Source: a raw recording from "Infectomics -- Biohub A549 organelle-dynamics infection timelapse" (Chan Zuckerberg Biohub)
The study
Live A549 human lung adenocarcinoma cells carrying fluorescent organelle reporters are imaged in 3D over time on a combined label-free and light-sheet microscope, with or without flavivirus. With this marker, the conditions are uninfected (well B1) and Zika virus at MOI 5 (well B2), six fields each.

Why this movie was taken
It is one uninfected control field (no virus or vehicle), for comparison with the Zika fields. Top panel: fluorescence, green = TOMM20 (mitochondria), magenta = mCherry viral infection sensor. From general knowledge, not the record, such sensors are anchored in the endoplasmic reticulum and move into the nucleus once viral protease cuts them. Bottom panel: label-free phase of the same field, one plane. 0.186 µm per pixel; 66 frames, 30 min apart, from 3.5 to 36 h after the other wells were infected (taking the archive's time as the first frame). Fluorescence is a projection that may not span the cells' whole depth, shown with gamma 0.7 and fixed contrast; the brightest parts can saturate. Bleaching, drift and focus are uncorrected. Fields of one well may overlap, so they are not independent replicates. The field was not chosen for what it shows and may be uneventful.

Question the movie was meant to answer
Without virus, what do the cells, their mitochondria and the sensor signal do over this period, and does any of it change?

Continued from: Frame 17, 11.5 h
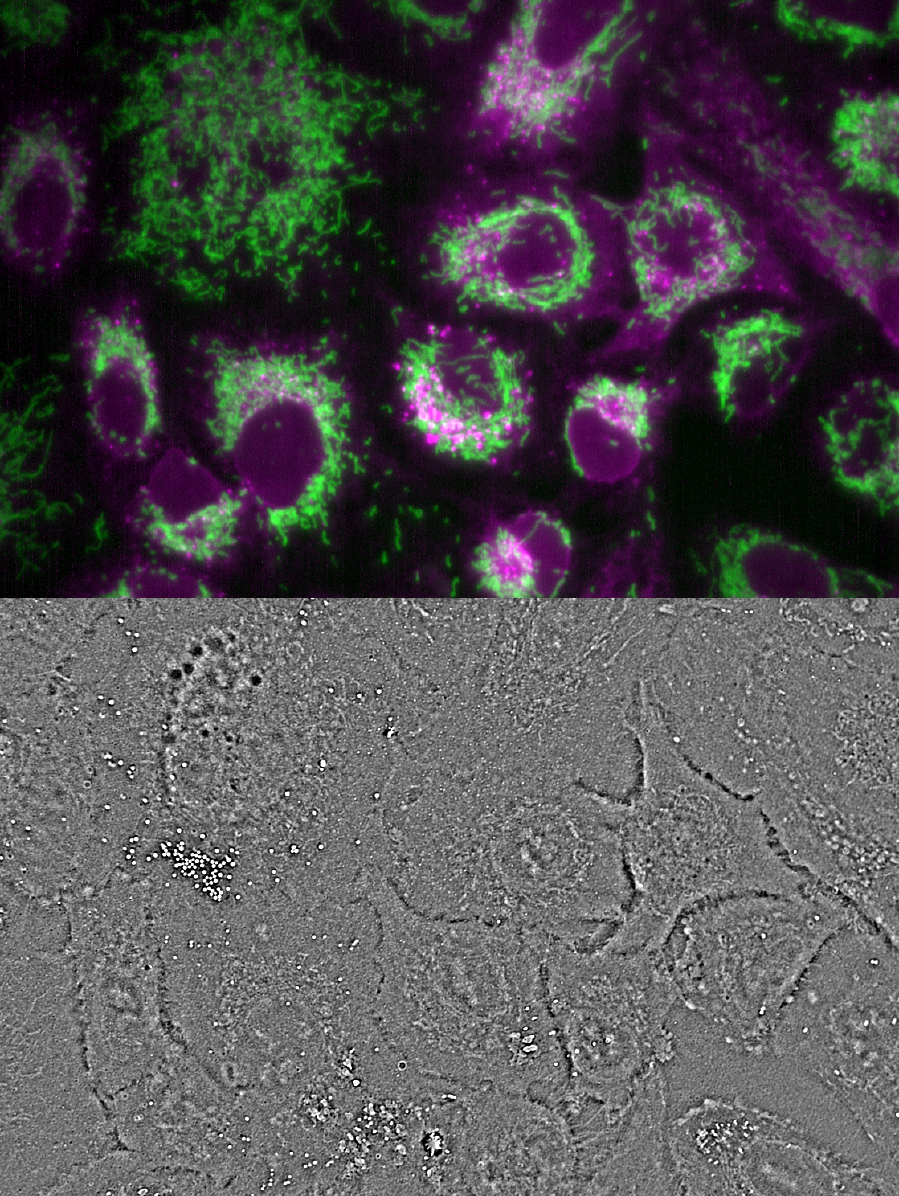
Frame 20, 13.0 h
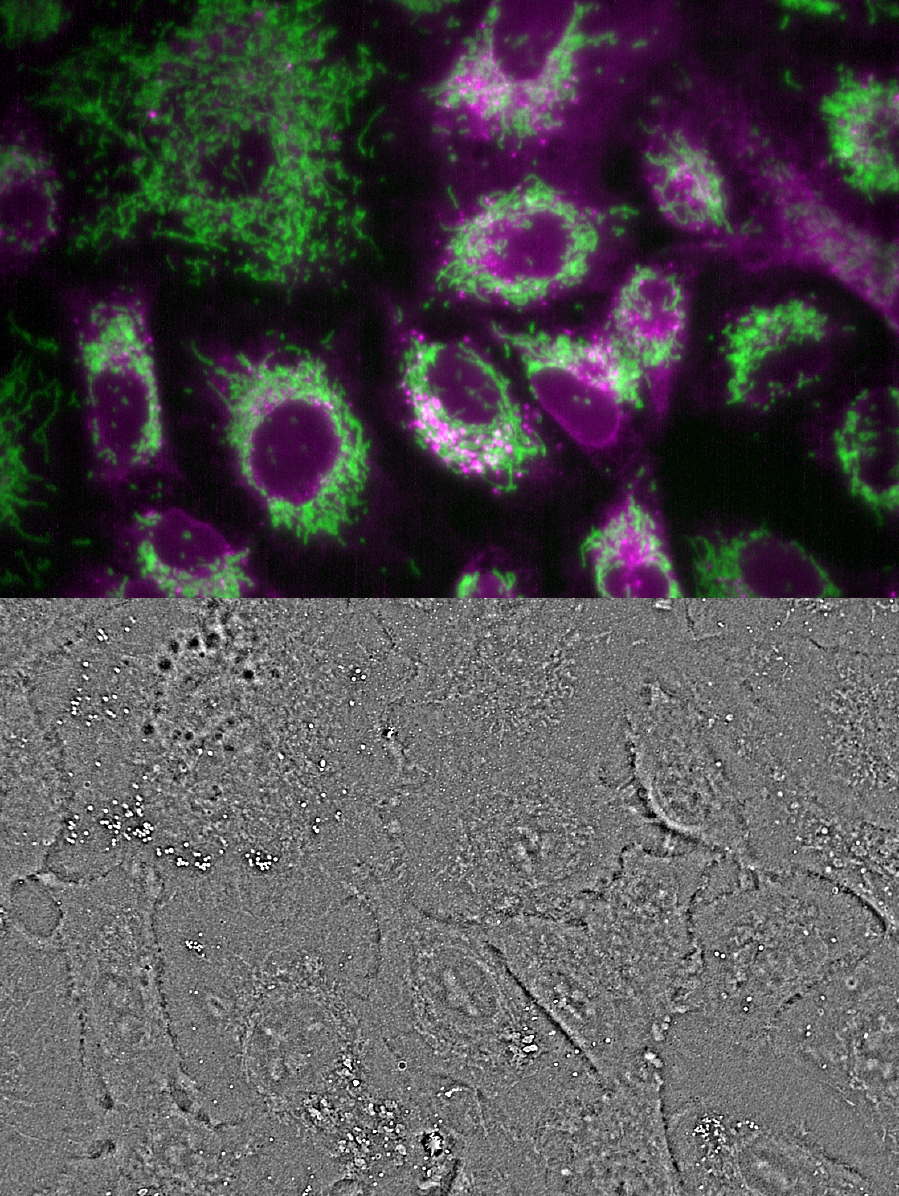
The right cell of the central pair divides, so I now read its angular shape and faded nuclear sensor at 11.5 h as mitotic entry rather than simple contraction. By 12.0 h it is round, and a dark bar excluding both TOMM20 and sensor crosses its middle, most likely the metaphase chromosome plate. By 12.5 h two daughters lie on either side of where the bar was, each inheriting mitochondria and sensor puncta. By 13.0 h both are respreading. The lower daughter settles against the upper daughter of the 10.5 h division, with mitochondria ringing a central sensor signal, probably a re-forming nucleus.

A second cell probably divides at the field's lower edge. It is rounded there at 12.0 h and beaded at 12.5 h, and by 13.0 h a newly spread cell with a dense puncta cluster reaches into view, while the lower daughter of the 10.5 h division slips partly out of the field.

The older upper daughter spreads and elongates, sending mitochondria toward the former spindle-shaped cell, where a straight border forms. In this neighbour, mitochondria largely clear from over the nucleus, leaving its sensor pool easier to see.

The large vacuolated cell's refractile granules disperse from their tight cluster. Mitochondria remain largely tubular and interphase nuclear sensor stays broadly steady, so division remains the main source of sensor relocalisation here.

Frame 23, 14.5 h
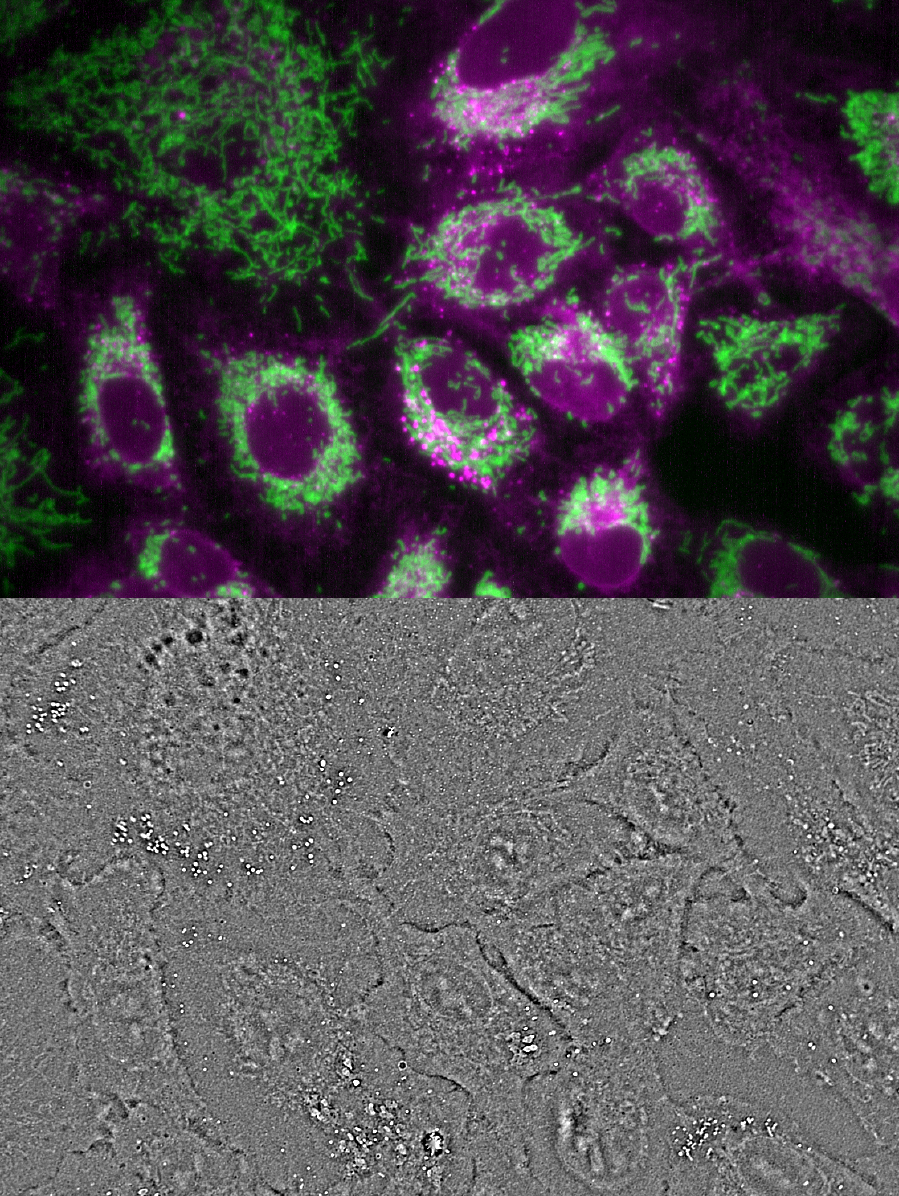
No cell divides in this interval; the recent daughters spread and polarise instead. The upper 12.5 h daughter, compact at 13.0 h, flattens until a clear nuclear sensor pool emerges from under its mitochondria, which gather to one side. Its sister elongates, running long mitochondria along its outer flank while sensor puncta disperse, probably as rebuilt microtubules extend into newly spread cytoplasm.

The older upper daughter, from the 10.5 h division, withdraws the mitochondria it sent toward the former spindle-shaped cell and caps them over one side of a rounder nucleus. The cell below, which came in from the lower edge at 13.0 h and is therefore probably not its sister, makes a similar cap with puncta at its core, likely around the centrosome. This cell too had probably just left mitosis, so gathering mitochondria and puncta to one side looks like a common early step after division here.

The remaining left cell of the central pair sends fine mitochondria well beyond its perinuclear ring from 13.5 h, and the right-hand crescent opens into a mesh crossing the nuclear area. Filaments stay long, without general fragmentation, and interphase nuclear sensor persists.

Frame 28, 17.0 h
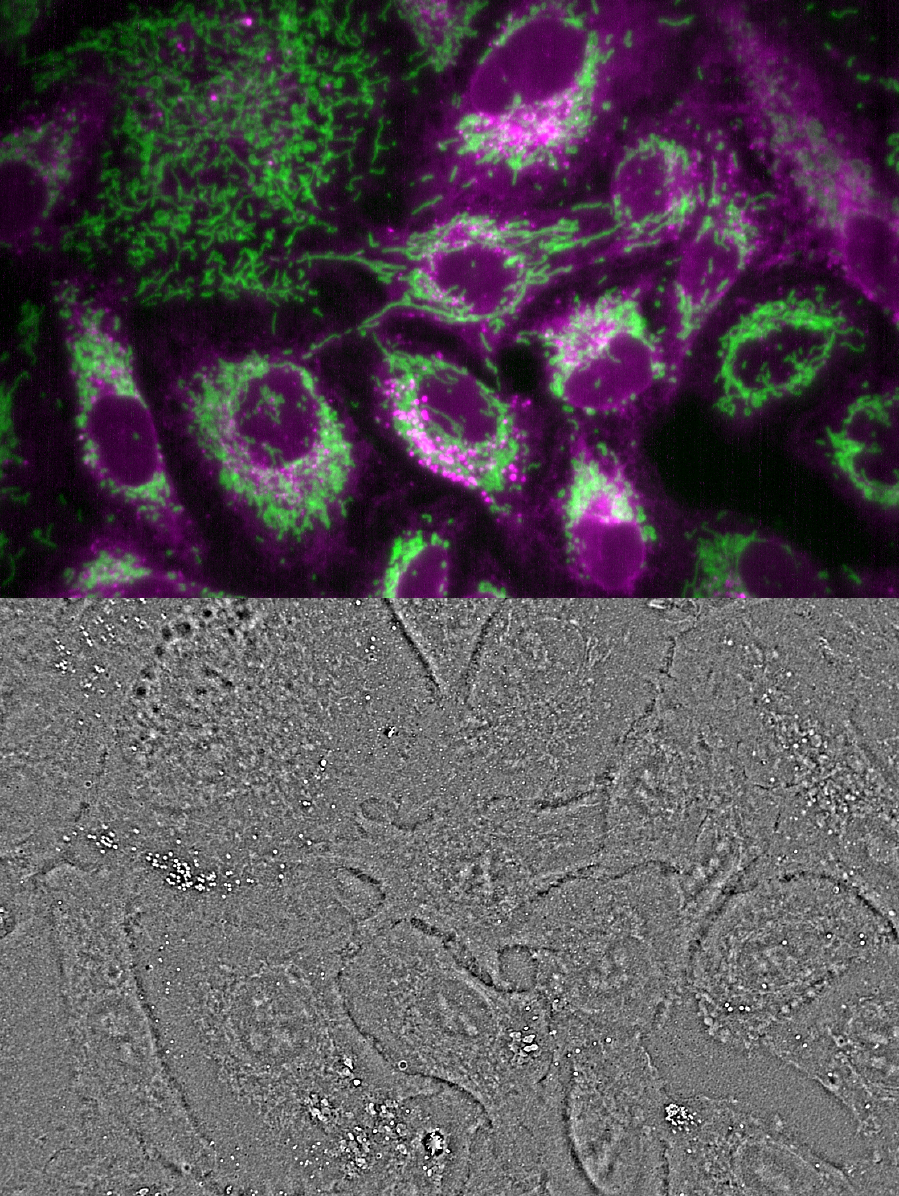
No cell divides; the cells mainly rearrange mitochondria and contacts. In the remaining left cell of the central pair, the perinuclear ring opens into long bundles along processes reaching toward neighbours on both sides, most clearly at 16.5–17.0 h. Microtubule-based transport into protrusions probably drives this.

The lower-left ring cell draws mitochondria and sensor puncta over its nucleus from 15.5 h, obscuring the nuclear sensor at 16.0 h. It never rounds, and the nuclear pool re-emerges by 17.0 h, so such encroachment alone, which I linked to possible mitotic entry at 10.0 h, is not a reliable sign of it. Slight flattening or focus change could contribute.

The sensor-poor right-hand cell gathers its mitochondrial mesh into a ring around a clearer nucleus. The elongated 12.5 h daughter slides up along its neighbour, and a small cell-free gap opens among the central cells, probably as their edges retract. The large vacuolated cell's mitochondria fill earlier clear zones while remaining mostly separate short tubules. Nuclear sensor elsewhere stays broadly steady.

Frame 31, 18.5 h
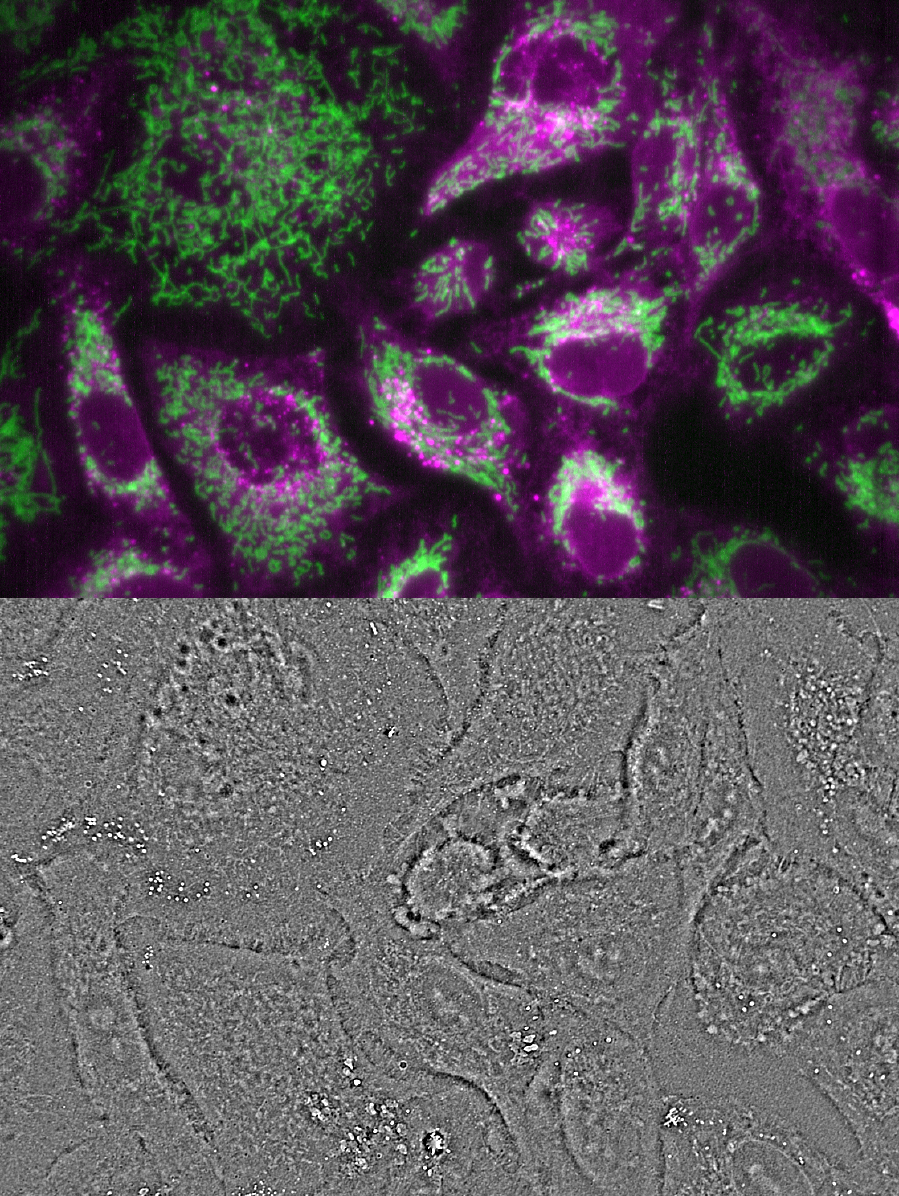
The remaining left cell of the central pair divides, so its long mitochondrial processes at 17.0 h preceded mitosis by about an hour. By 17.5 h it has pulled in most of them. By 18.0 h it is a smooth oval, with short mitochondria and puncta scattered around a dark centre that excludes both reporters, probably chromosomes and spindle. By 18.5 h it is two daughters with ruffled, beaded margins, probably cortical blebbing as they exit mitosis. In the upper daughter, mitochondria radiate from clustered puncta like spokes, suggesting alignment along a centrosomal microtubule aster; neither daughter shows a distinct nuclear sensor pool yet.

The large upper cell extends a tapered, mitochondria-filled edge beside the rounding cell, probably into space it vacated, and neighbours close the small cell-free gap.

In the lower-left ring cell, mitochondria disperse and puncta crowd a dimmer, less distinct nucleus by 18.5 h. Mitotic entry or flattening could explain this, but it has not rounded. Other interphase cells largely keep nuclear sensor and filamentous mitochondria.

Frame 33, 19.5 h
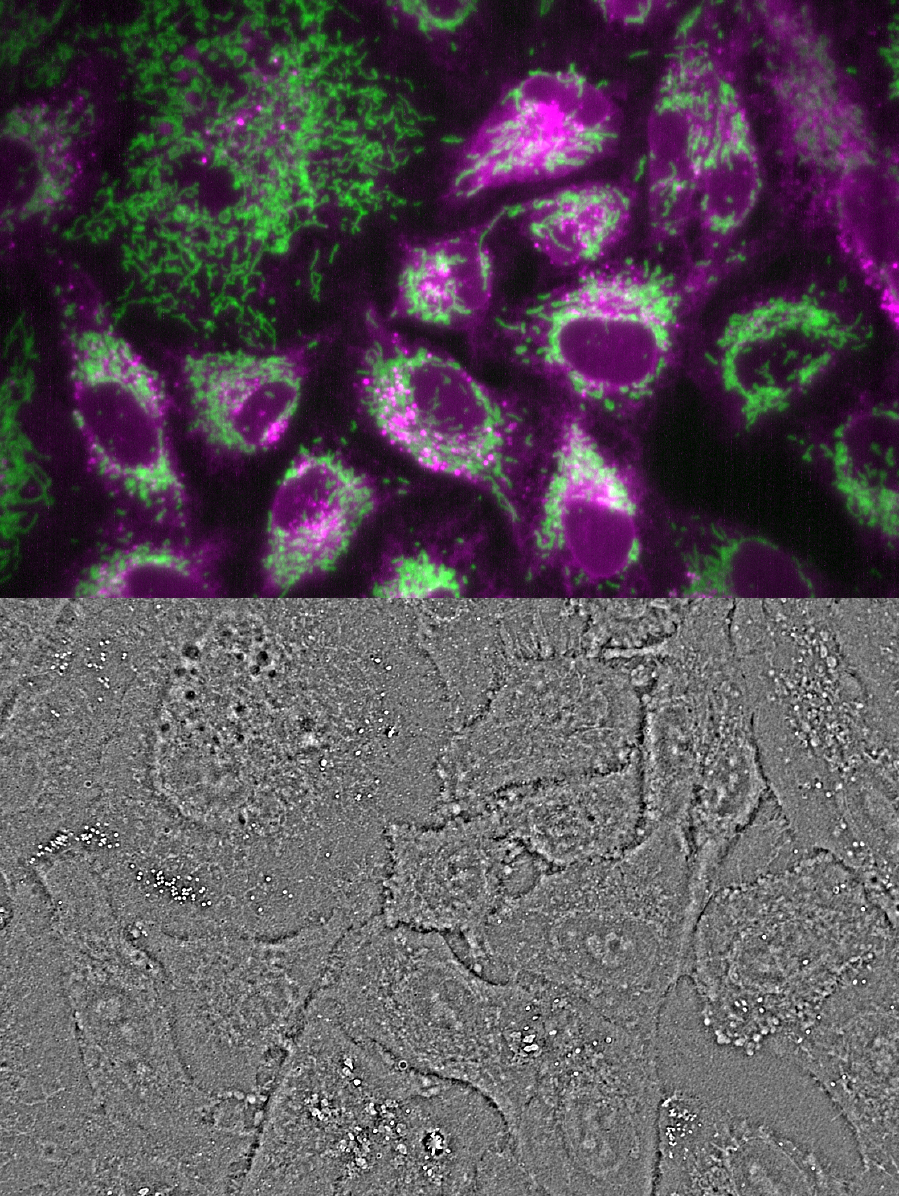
Two more cells go through mitosis, quickly. The lower-left ring cell is still spread at 18.5 h. By 19.0 h it has rounded and cleaved into two lobes, with spikes around it that are probably retraction fibres marking its former footprint, and short mitochondria and puncta fill both lobes. By 19.5 h two flat daughters lie apart, each with a nuclear sensor pool and puncta beside it. Its crowded, dimmer nucleus at 18.5 h was therefore probably mitotic entry.

The large upper cell withdraws its tapered edge and becomes a beaded, two-lobed body by 19.0 h, cut by the field's edge. One daughter has respread into the old territory by 19.5 h with a dense puncta cluster; its probable sister stays at the edge.

The 18.5 h daughters flatten and regain nuclear sensor, clearest in the lower one, as their radial mitochondria become interphase networks. A thin mitochondrial strand runs from the lower toward its sister, perhaps along a remaining bridge, though continuity is unproven.

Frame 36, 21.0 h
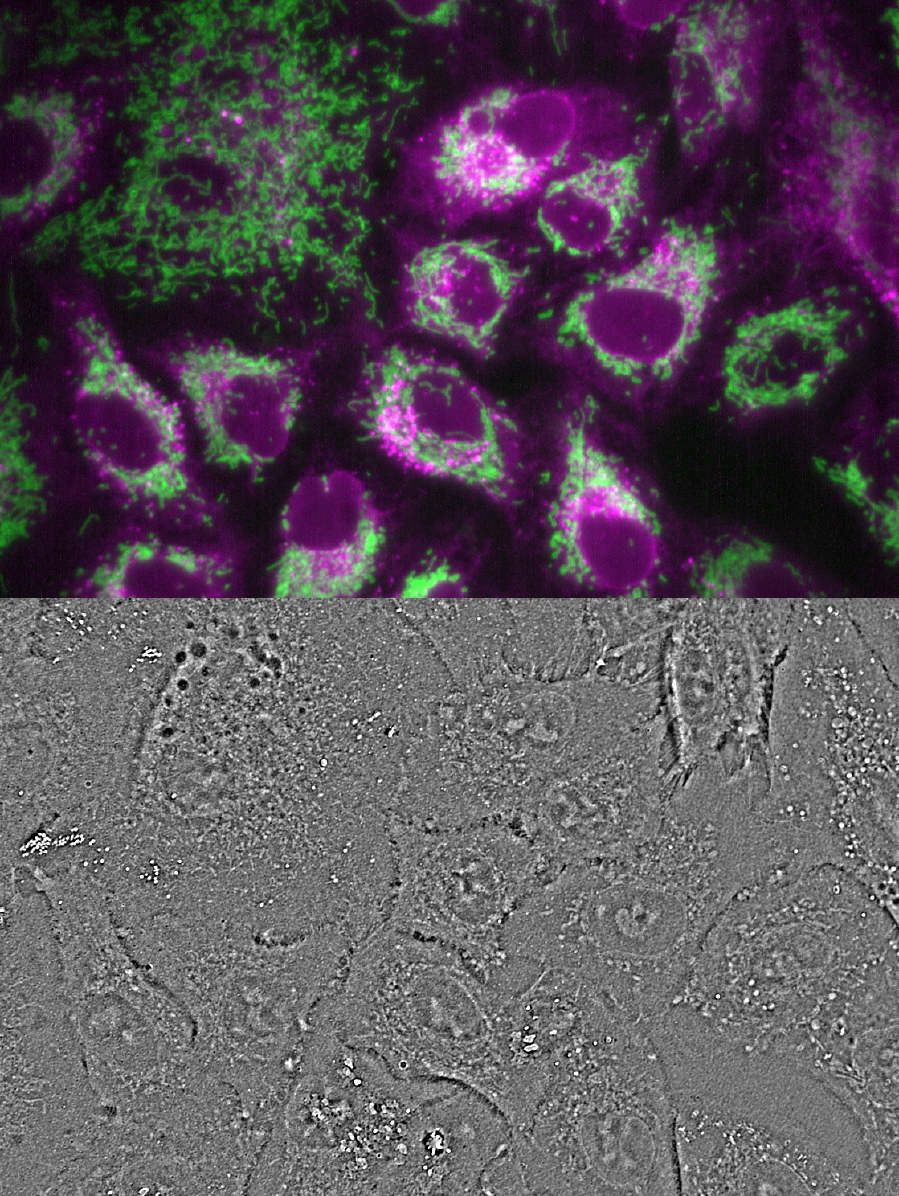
No cell divides in this interval; the recent daughters complete their return to interphase. In the 18.5 h pair, the mitochondrial strand shortens by 20.0 h and is gone by 20.5 h, probably withdrawn as the sisters separated, though abscission itself is not visible. Both then ring a clear sensor-positive nucleus with mitochondria, and their phase borders flatten while nucleoli become distinct. The 19.5 h left-hand daughters also gain larger-looking nuclei as mitochondria and puncta shift to one side.

In the bright upper daughter, the dense puncta cluster loosens, and a small sensor-containing compartment sits beside the main nucleus, perhaps a nuclear lobe or a micronucleus left by uneven chromosome segregation.

The two 12.5 h daughters, now side by side at the upper right with two distinct nuclei, leave together. Their long trailing tail detaches by 20.0 h and both contract toward the field's edge behind a shared spiky rear that probably holds retraction fibres. The sensor-poor right-hand cell loses its beaded margin by 21.0 h without dividing, so such beading can be reversible edge remodelling. Mitochondria elsewhere stay filamentous.

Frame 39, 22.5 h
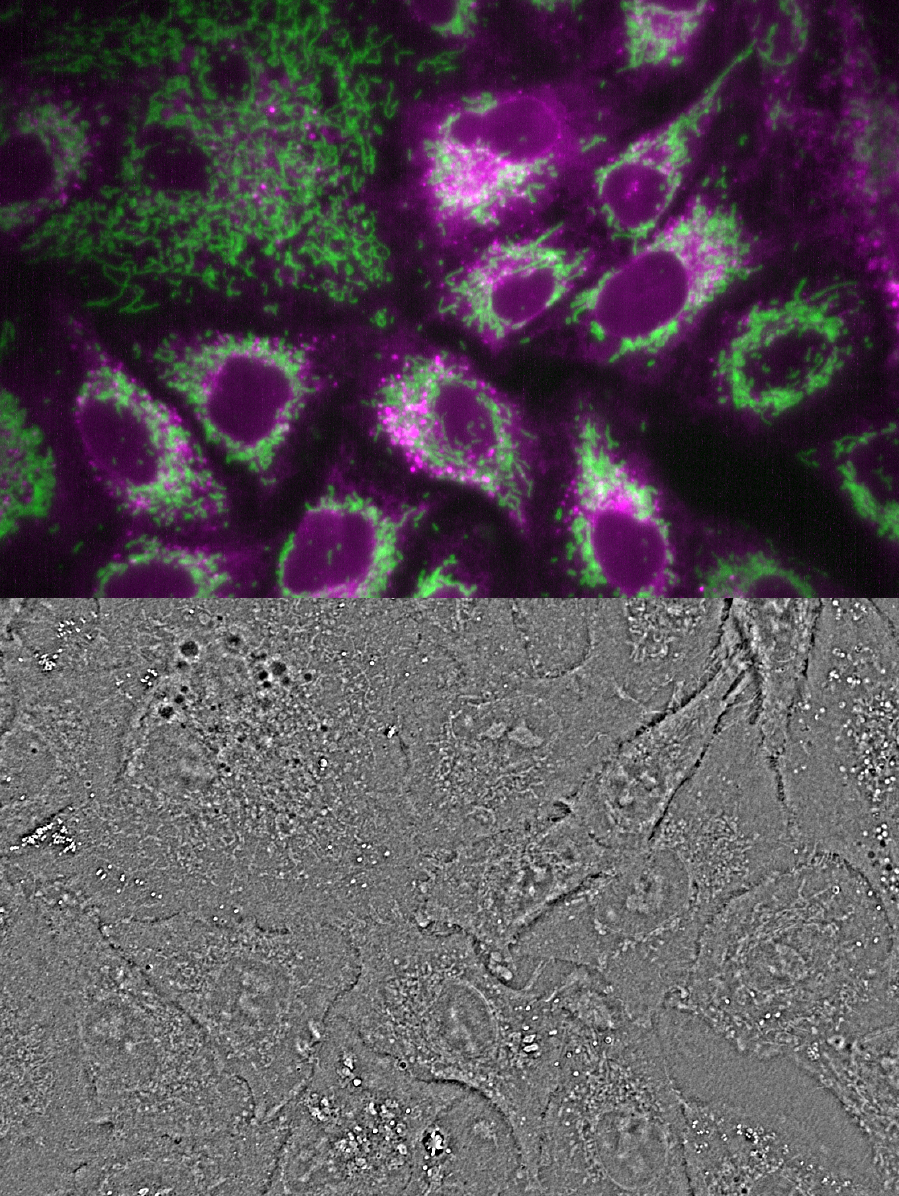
No cell divides in this interval, and the strongest change is migration and polarisation of the 18.5 h daughters. The upper one elongates from 21.5 h and by 22.5 h sends a tapered, mitochondria-filled process nearly 30 µm from its nucleus to the spiky upper-right cells, whose own rear has narrowed and withdrawn. The phase image shows thick-looking edges along this spindle. Microtubule transport probably carries mitochondria into the process, while actomyosin tension straightens the cell. Its sister follows, its nucleus moving about 8 µm.

In both daughters of the left-hand division at 19.0–19.5 h, one of them now near the bottom edge, one-sided mitochondria spread around the nucleus, so polarity remains reversible.

The bright daughter's small compartment now looks continuous with the main nucleus, favouring a lobe over a micronucleus. The large vacuolated cell shows two mitochondria-poor zones, supporting a binucleate or lobed nucleus. Nuclear sensor and filamentous mitochondria persist elsewhere.

